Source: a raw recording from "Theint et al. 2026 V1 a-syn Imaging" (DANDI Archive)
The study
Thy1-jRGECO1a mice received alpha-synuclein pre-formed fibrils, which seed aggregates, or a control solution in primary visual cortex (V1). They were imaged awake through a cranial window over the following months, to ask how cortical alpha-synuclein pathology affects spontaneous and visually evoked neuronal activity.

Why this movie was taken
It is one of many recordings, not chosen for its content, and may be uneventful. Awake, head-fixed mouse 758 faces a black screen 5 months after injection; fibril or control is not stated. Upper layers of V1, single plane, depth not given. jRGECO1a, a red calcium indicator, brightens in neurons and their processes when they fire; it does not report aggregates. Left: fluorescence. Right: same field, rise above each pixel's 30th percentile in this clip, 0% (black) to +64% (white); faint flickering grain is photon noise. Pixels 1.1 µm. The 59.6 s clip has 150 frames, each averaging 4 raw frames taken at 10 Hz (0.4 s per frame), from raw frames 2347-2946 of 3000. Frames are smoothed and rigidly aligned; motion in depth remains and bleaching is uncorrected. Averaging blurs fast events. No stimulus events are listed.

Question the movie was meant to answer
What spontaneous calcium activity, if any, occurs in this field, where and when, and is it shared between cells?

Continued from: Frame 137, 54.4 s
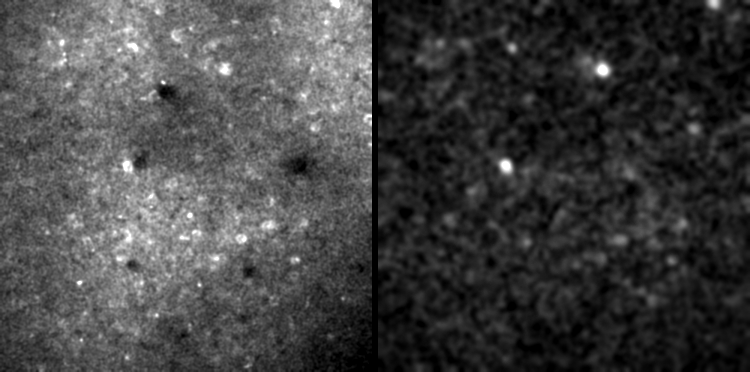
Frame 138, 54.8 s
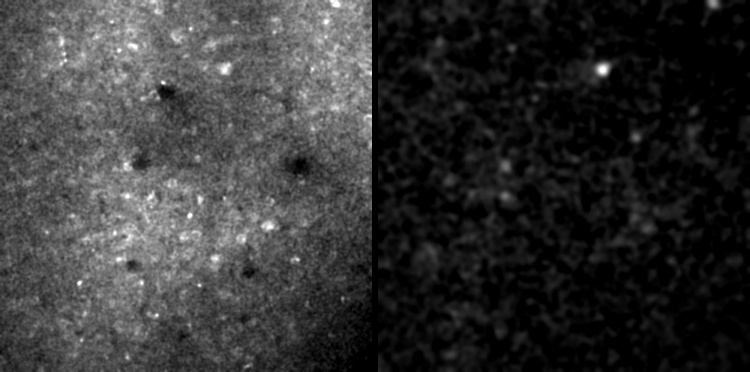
One neuron keeps firing strongly as most of the field goes quiet. The soma right of the upper vessel stays well above baseline and bright in the fluorescence while the diffuse signal falls, which fits repeated spikes holding its calcium up since 52.8 s.

The soma beside the small left vessel drops from the top of the scale to about 25% above baseline. The Thy1-jRGECO1a signal halves in under 0.2 s after a response [PMC6181368], so ordinary calcium clearance after a short burst accounts for this fall. The contrast between the two cells is therefore probably one of firing: sustained in the first, finished in the second. A source at the top edge near the right corner persists more weakly.

Two faint sources appear, below the small left vessel and left of the large right-hand one; they may be modest firing. Their weakness gives no support for synchrony. Vessel outlines and steady puncta keep their pattern, so the quiet elsewhere is probably neuronal rather than a loss of focus.

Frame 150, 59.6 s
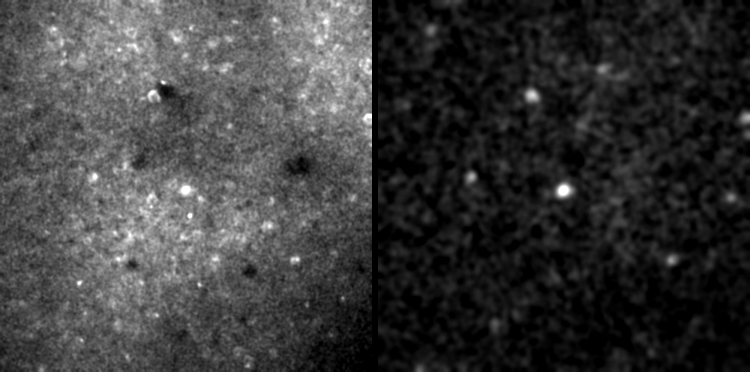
Sparse, repeated firing of individual neurons continues to the end of the clip. The soma right of the upper vessel stays strong to 55.6 s and is lost by 56.4 s, then returns from 57.6 s, peaks at 58.0 s and fluctuates until it weakens at 59.6 s: probably renewed spiking as calcium is repeatedly cleared. The lull at 56.4 to 57.2 s is broken only by weak sources and a bottom-edge cell at 56.8 s (39%), at the site active at 51.2 to 51.6 s. A central soma, at the site that fired alone at 8.4 s, is strong at 58.0 and 58.4 s, dips to 27% at 58.8 s and is at the top of the scale at 59.2 and 59.6 s, suggesting two bursts. The source beside the small left vessel returns at 58.0 and 58.8 s, as expected of the real neuron seen at 54.4 s.

By 59.6 s the vessel-side soma, rising since 59.2 s, and one farther left have joined, while a lower-right source persists from 57.6 s. Shared recurrent or arousal input could cause this clustering, but peaks differ between cells.

Overall, this field shows sparse, recurring activity with loose overlap; tight network synchrony is not established.

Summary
Upper-layer V1 pyramidal neurons exchange recurrent and thalamic input. When they spike, calcium enters and brightens jRGECO1a, then is cleared; in Thy1-jRGECO1a mice the signal halves in about 0.11 to 0.18 s [PMC6181368]. Here individual neurons fired sparsely in turn between near-silent spells (22.8-23.2, 25.2-25.6, 28.8-29.2, 52.4 s). A central soma burst at 8.4 s and again at 58.0-59.6 s. The soma beside the upper vessel burst at 20.0-20.8, 38.8-40.4, 42.0 and 53.2-53.6 s, and the soma right of that vessel at 38.0-38.8, 39.6-40.0, 45.2-45.6, 52.8-55.6 and 57.6-58.0 s.

Several cells rose together at 14.4, 38.8, 48.0 and 58.0 s. At 38.8 and 48.0 s the diffuse signal reached about 18 and 12%, then most cells lost much of their signal in 0.4 s, as clearance predicts. Vessels, rings and puncta kept nearly the same pattern throughout, so neuropil activity explains the diffuse rises better than depth motion. Slight shifts at 38.8, 43.6 and 48.0 s cannot be excluded.

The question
Largely answered for where and when. Scattered somata across the field brighten for one to several frames, and some recur. Compact signals against a low or falling diffuse signal are the best evidence: 8.4, 14.4, 20.4, 38.0-38.4, 40.4, 42.0, 52.8-55.6 and 59.6 s.

Sharing is modest. Across 34 active sites, up to five began to rise in the same frame, and onsets clustered more than when each site's timing was shuffled. Outside the 38.8 and 48.0 s episodes the excess depended on the threshold chosen, and pairwise correlations averaged only about 0.01. A few loose group events therefore stand out from mostly independent firing; tight synchrony is not shown, and 60 s is short. Treatment is unknown and aggregates are invisible, so this clip says nothing about the effect of alpha-synuclein.

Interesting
1. A few neurons supply much of the activity. The two somata near the upper vessel each burst several times, while most sites were active once or twice. These cells may be more excitable or better connected. Recurrence is secure, the reason is a guess. Test with longer, depth-corrected recordings and shuffled event times.

2. The diffuse signal rises across the field within a second (6.8, 14.0, 36.4, 38.8, 43.6, 48.0 s), at 36.0 and 42.8 s in the lower half first. Steady puncta do not brighten with it, which argues against a change in illumination. Shared neuropil input is likely; arousal or movement as its trigger is a guess. Test with pupil and movement tracking and a calcium-insensitive reference label.

3. Small puncta remain bright at the same sites from 0.0 to 59.6 s, showing little sign of transients. They could be jRGECO1a in lysosomes, known in these mouse lines [PMC6181368] and shown with LAMP-1 after viral expression [PMC4846379], or lipofuscin. Persistence is secure, identity is not. Test with LAMP-1 staining and spectral imaging of unlabelled mice, comparing fibril and control animals.

